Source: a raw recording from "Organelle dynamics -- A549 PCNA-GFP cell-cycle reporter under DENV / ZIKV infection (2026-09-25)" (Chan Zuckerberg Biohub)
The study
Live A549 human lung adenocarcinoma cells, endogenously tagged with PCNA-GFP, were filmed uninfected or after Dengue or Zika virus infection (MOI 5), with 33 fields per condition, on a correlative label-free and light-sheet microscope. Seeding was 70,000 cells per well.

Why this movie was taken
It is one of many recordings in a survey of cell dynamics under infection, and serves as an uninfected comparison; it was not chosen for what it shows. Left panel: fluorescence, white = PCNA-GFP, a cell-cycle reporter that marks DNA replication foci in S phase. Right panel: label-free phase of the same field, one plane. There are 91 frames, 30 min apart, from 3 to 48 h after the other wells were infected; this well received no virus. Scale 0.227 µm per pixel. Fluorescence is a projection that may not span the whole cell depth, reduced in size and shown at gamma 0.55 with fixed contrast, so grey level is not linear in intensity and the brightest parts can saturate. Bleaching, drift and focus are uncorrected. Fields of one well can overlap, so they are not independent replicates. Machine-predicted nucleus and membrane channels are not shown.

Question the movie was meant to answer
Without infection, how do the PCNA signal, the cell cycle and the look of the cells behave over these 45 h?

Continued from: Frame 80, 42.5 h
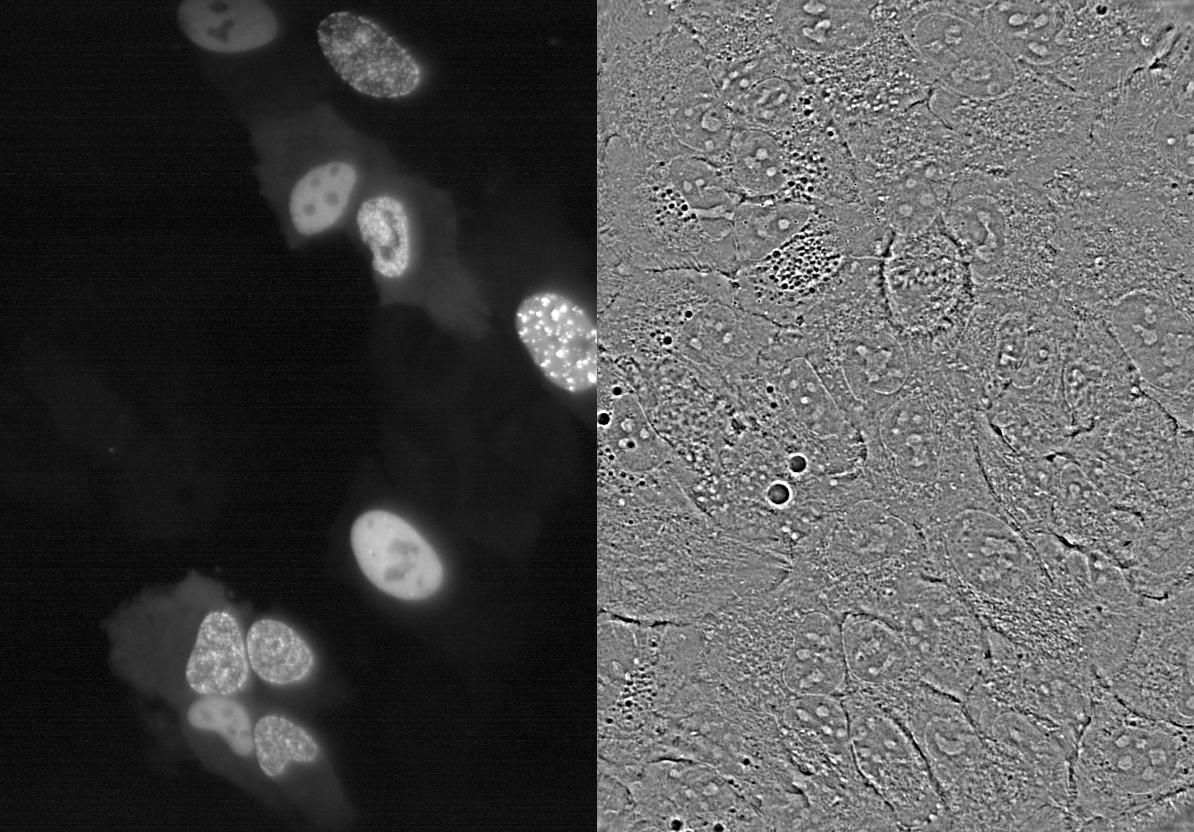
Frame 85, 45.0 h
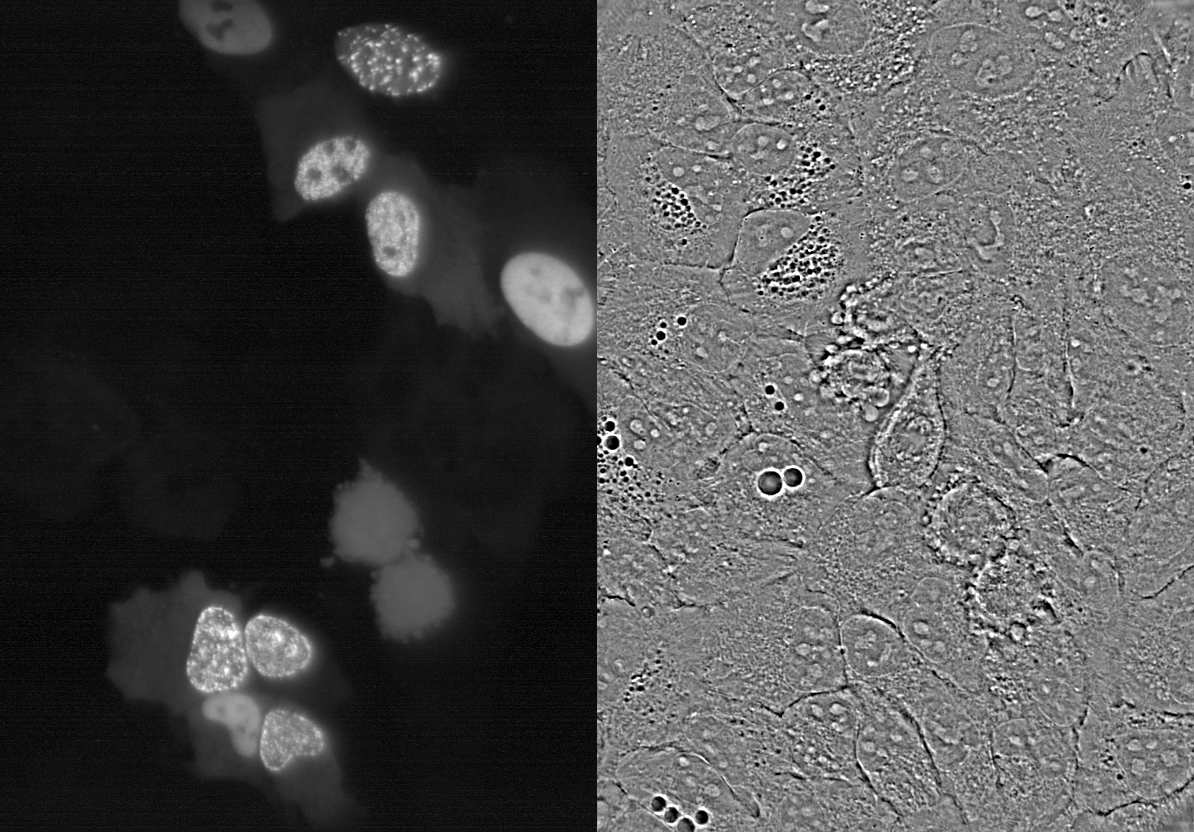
The large cell leaves G2 and divides, its last tiny foci having gone by 43.0-43.5 h. Envelope breakdown between 43.5 and 44.0 h spreads PCNA evenly through the retracting cell. At 44.5 h the round cell holds a bar in phase, probably the metaphase plate; by 45.0 h there are two blebbing bodies, still without clear nuclear PCNA. Its G2 lasted only about 1-2 h. The right-edge nucleus clears its bulk late-S foci by 43.0 h, after 13-14 h of replication, and remains in G2.

The slower sister from the 29.0 h pair starts S between 43.0 and 43.5 h. Its G1 of about 14 h was therefore long rather than quiescent, and 3-4 h longer than its sister's. The nucleus near the top now shows fewer, larger late-S foci. The topmost and fourth gap-side nuclei stay smooth, about 28 and 20 h after their nuclei re-formed.

A PCNA-dim left-edge cell shows two separated bars, probably anaphase chromosomes, at 43.5 h. Another, retracted at 44.5 h, blebs by 45.0 h; division is likely, but death remains possible.

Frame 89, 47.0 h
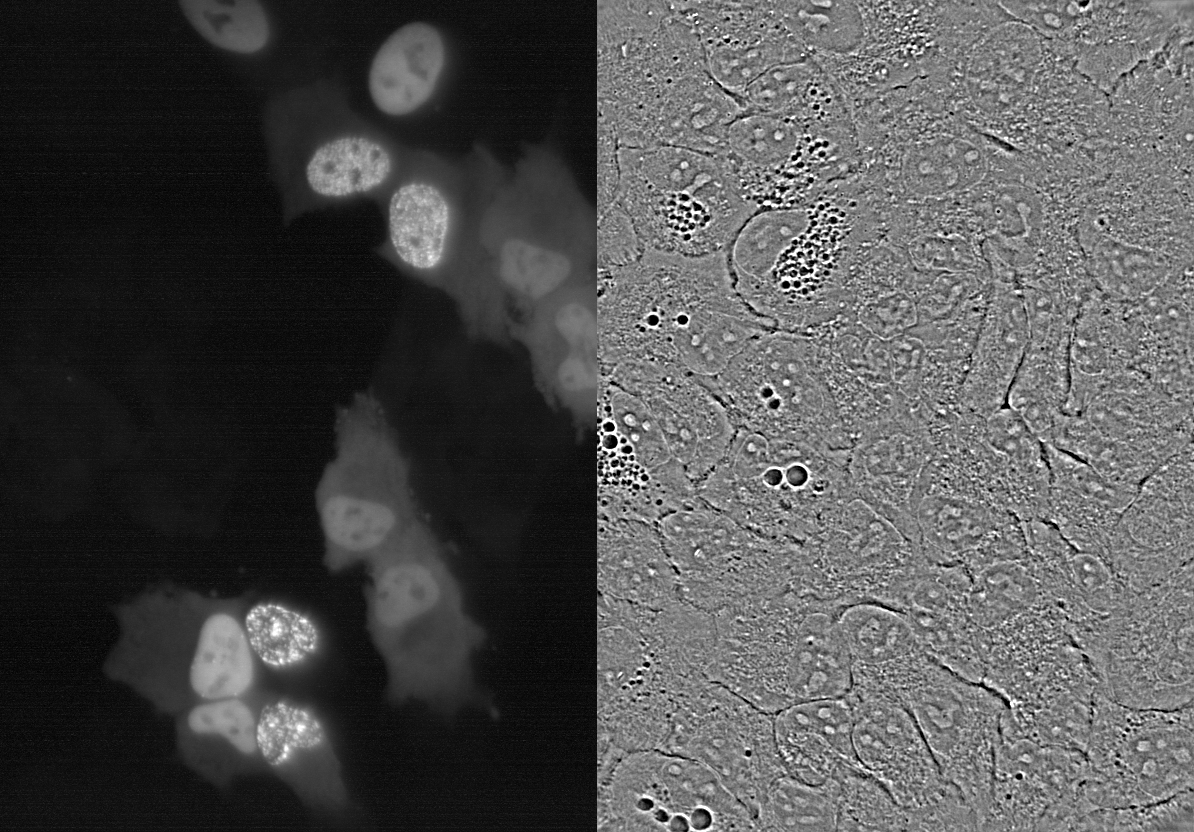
The right-edge cell completes G2 and divides, about 1.5 h behind the large cell that entered S phase around the same time. Its envelope broke down between 45.0 and 45.5 h, 2-3 h after bulk replication. A faint dark bar crosses the diffuse PCNA at 45.5 h, probably the metaphase plate; two bodies are visible by 46.0 h and re-formed nuclei by 46.5 h. One daughter's nucleus looks lobed or paired, so a segregation error is possible. The large cell's daughters regain nuclei between 45.5 and 46.0 h, then concentrate PCNA as they spread in early G1.

The nucleus near the top cleared its late-S foci by 45.5 h, after about 15-16 h of replication. One gap-side nucleus gathers coarse foci until 46.5 h, then is smooth by 47.0 h, in G2; two companions now show late-S foci. The fourth and the topmost remain smooth, while the 29.0 h sisters keep replicating.

The PCNA-dim blebbing cell had flattened by 45.5 h, favouring division over death.

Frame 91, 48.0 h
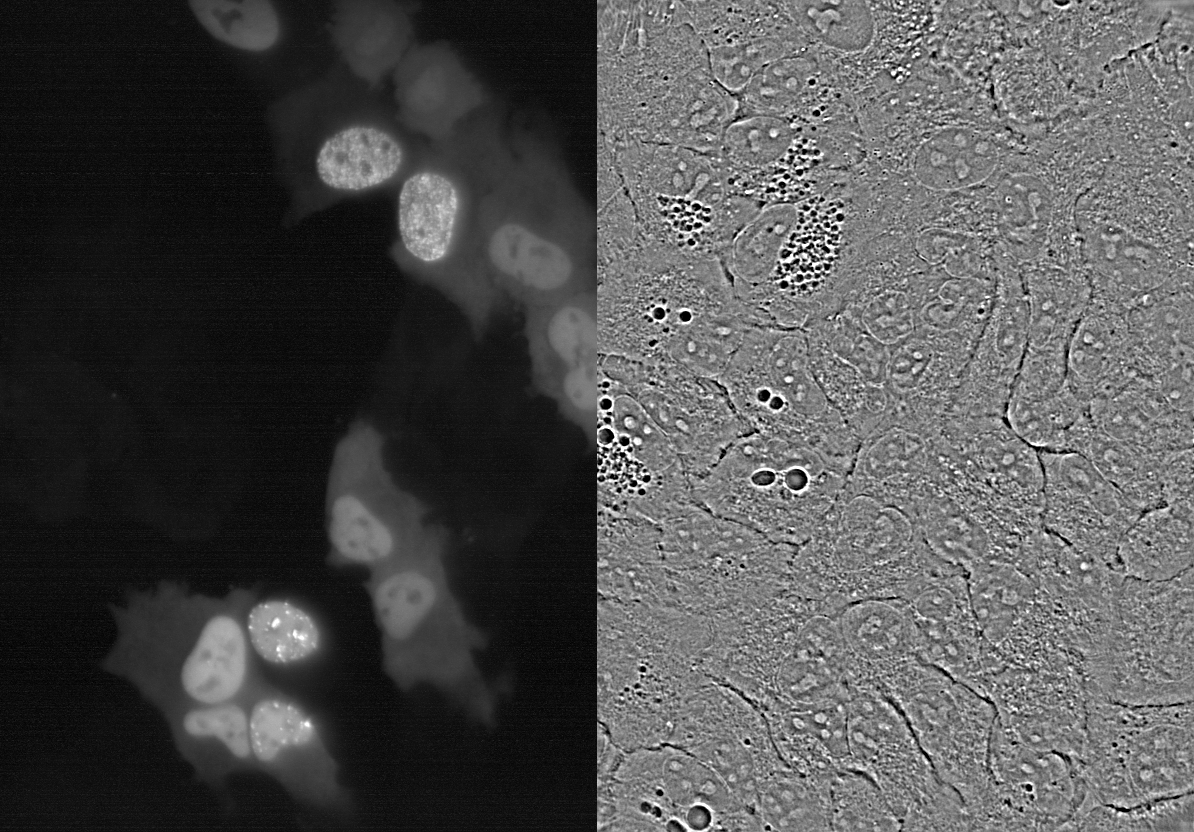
The nucleus near the top completes G2 and divides within an hour. Its envelope broke down between 47.0 and 47.5 h, spreading PCNA through a rounded cell crossed by a dark bar, probably the metaphase plate excluding PCNA. By 48.0 h two daughters are spreading, with only slightly brighter centres, so nuclear import is probably just beginning. Its G2 lasted about 1.5-2.5 h.

The two replicating gap-side nuclei are finishing S phase. Large late-S foci dwindle to a few in a brightening nucleoplasm as clamps unload; both have replicated for about 14-14.5 h. Their smooth companion, about 23 h from nuclear re-formation, and the topmost nucleus, about 31 h, still show no replication. The topmost cell's sister has meanwhile completed S phase and divided, so the two have taken opposite courses. The 29.0 h sisters remain in S, one with clear nucleoli and the other with foci over them, fitting their staggered entry.

The right-edge and large-cell daughters continue early G1, and the lobed or paired nucleus persists. Uninfected cells thus keep cycling to the end, with G1 varying most.

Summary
These uninfected A549 cells proliferate asynchronously, and PCNA reports where each labelled cell is in its cycle. In G1 and G2 the clamp is mostly soluble, giving smooth nuclei around dark nucleoli. In S phase it loads onto replication sites: fine foci (central nucleus, 3.0 h) give way to a few large ones (24.5 h), then it unloads. When the nuclear envelope breaks down it spreads through the rounded cell, and daughters re-import it as they flatten.

The central cell finished S by 13.0 h and divided by 17.0 h. Three others divided around 24.0-24.5 h. One daughter born at 5.0 h completed a cycle of about 23 h by 28.0 h and divided. Later generations replicated from about 29 h, with further divisions at 44-48 h. Where both ends were seen, S phase lasted about 12.5-16.5 h; G2, counted from bulk clamp unloading, about 1-4.5 h; and envelope breakdown to nuclear re-formation about 0.5-1.5 h. Completed G1s ranged from about 4-5.5 to 14 h, while two nuclei had still not replicated after about 23 and 31 h. Division and spreading closed the gap in the monolayer.

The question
The movie answers this clearly for individual PCNA-bright cells, but only partly for the population. S-phase foci evolve in an ordered sequence (3.0, 15.5, 24.5, 37.5 h), envelope breakdown disperses PCNA, and daughters re-form nuclei (24.5 and 48.0 h). Cells round, bleb and respread during division, while the monolayer becomes denser and largely continuous. Vesicle- and droplet-rich cells also occur without virus, and some of them divide (13.0-14.5 h), so neither feature by itself signals infection or dying.

Only a few related lineages are bright enough to time, and 30-min sampling limits short phases. PCNA-dim cells divide too, but cannot be staged. Uncorrected bleaching, uneven illumination and focus limit reading intensity trends as expression changes, and with no infected field here, no viral effect can be judged.

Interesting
1. G1 diverges between close relatives. The central cell's lower daughter entered S after about 12 h and divided by 45.0 h, but her sister, the topmost nucleus, was unreplicated about 31 h after birth. The 29.0 h sisters entered S 3-4 h apart, and one gap-side nucleus waited at least 23 h. The topmost nucleus also lost about half its PCNA signal between 20 and 34 h while the 29.0 h pair brightened after birth; PCNA loss marks quiescence in other cells (PMC5464964), though drift to the field's dimmer edge contributes. About a fifth of A549 cells lower CDK2 activity after mitosis, dependent on p21 (PMC11876327), so inherited damage acting through p21 is a good candidate; crowding is another. I am confident of the delay and moderately so of quiescence. A CDK2 activity reporter, followed by p21, Ki67 and 53BP1 staining of tracked cells, would test this.

2. Several PCNA-dim cells hold large clusters of round, dark bodies by 48.0 h. Counts of such compact bodies rise roughly three- to eightfold between 3 and 48 h in all five uninfected fields examined from this well, though rising contrast in the denser layer inflates this. They may be lipid droplets accumulating with density or nutrient change, which matters because flaviviruses exploit lipid droplets (PMC7662613), but they could equally be fluid vacuoles: they look dark where nucleoli look bright. My confidence is good that they increased and low on their identity. BODIPY staining with density and medium controls would test it.

3. Some nuclei are lobed: gap-side nuclei at 37.5 h and a right-edge daughter from 46.5 h. Segregation errors or faulty envelope re-formation are possible, but overlap in projection could mimic lobing. The dumbbell-shaped gap-side nucleus at 3.0 h smoothed within about 2.5 h, and a lobed gap-side nucleus entered S, so lobing can be transient and does not block replication. My confidence in an error is low. Faster three-dimensional imaging of H2B and lamin would distinguish these.

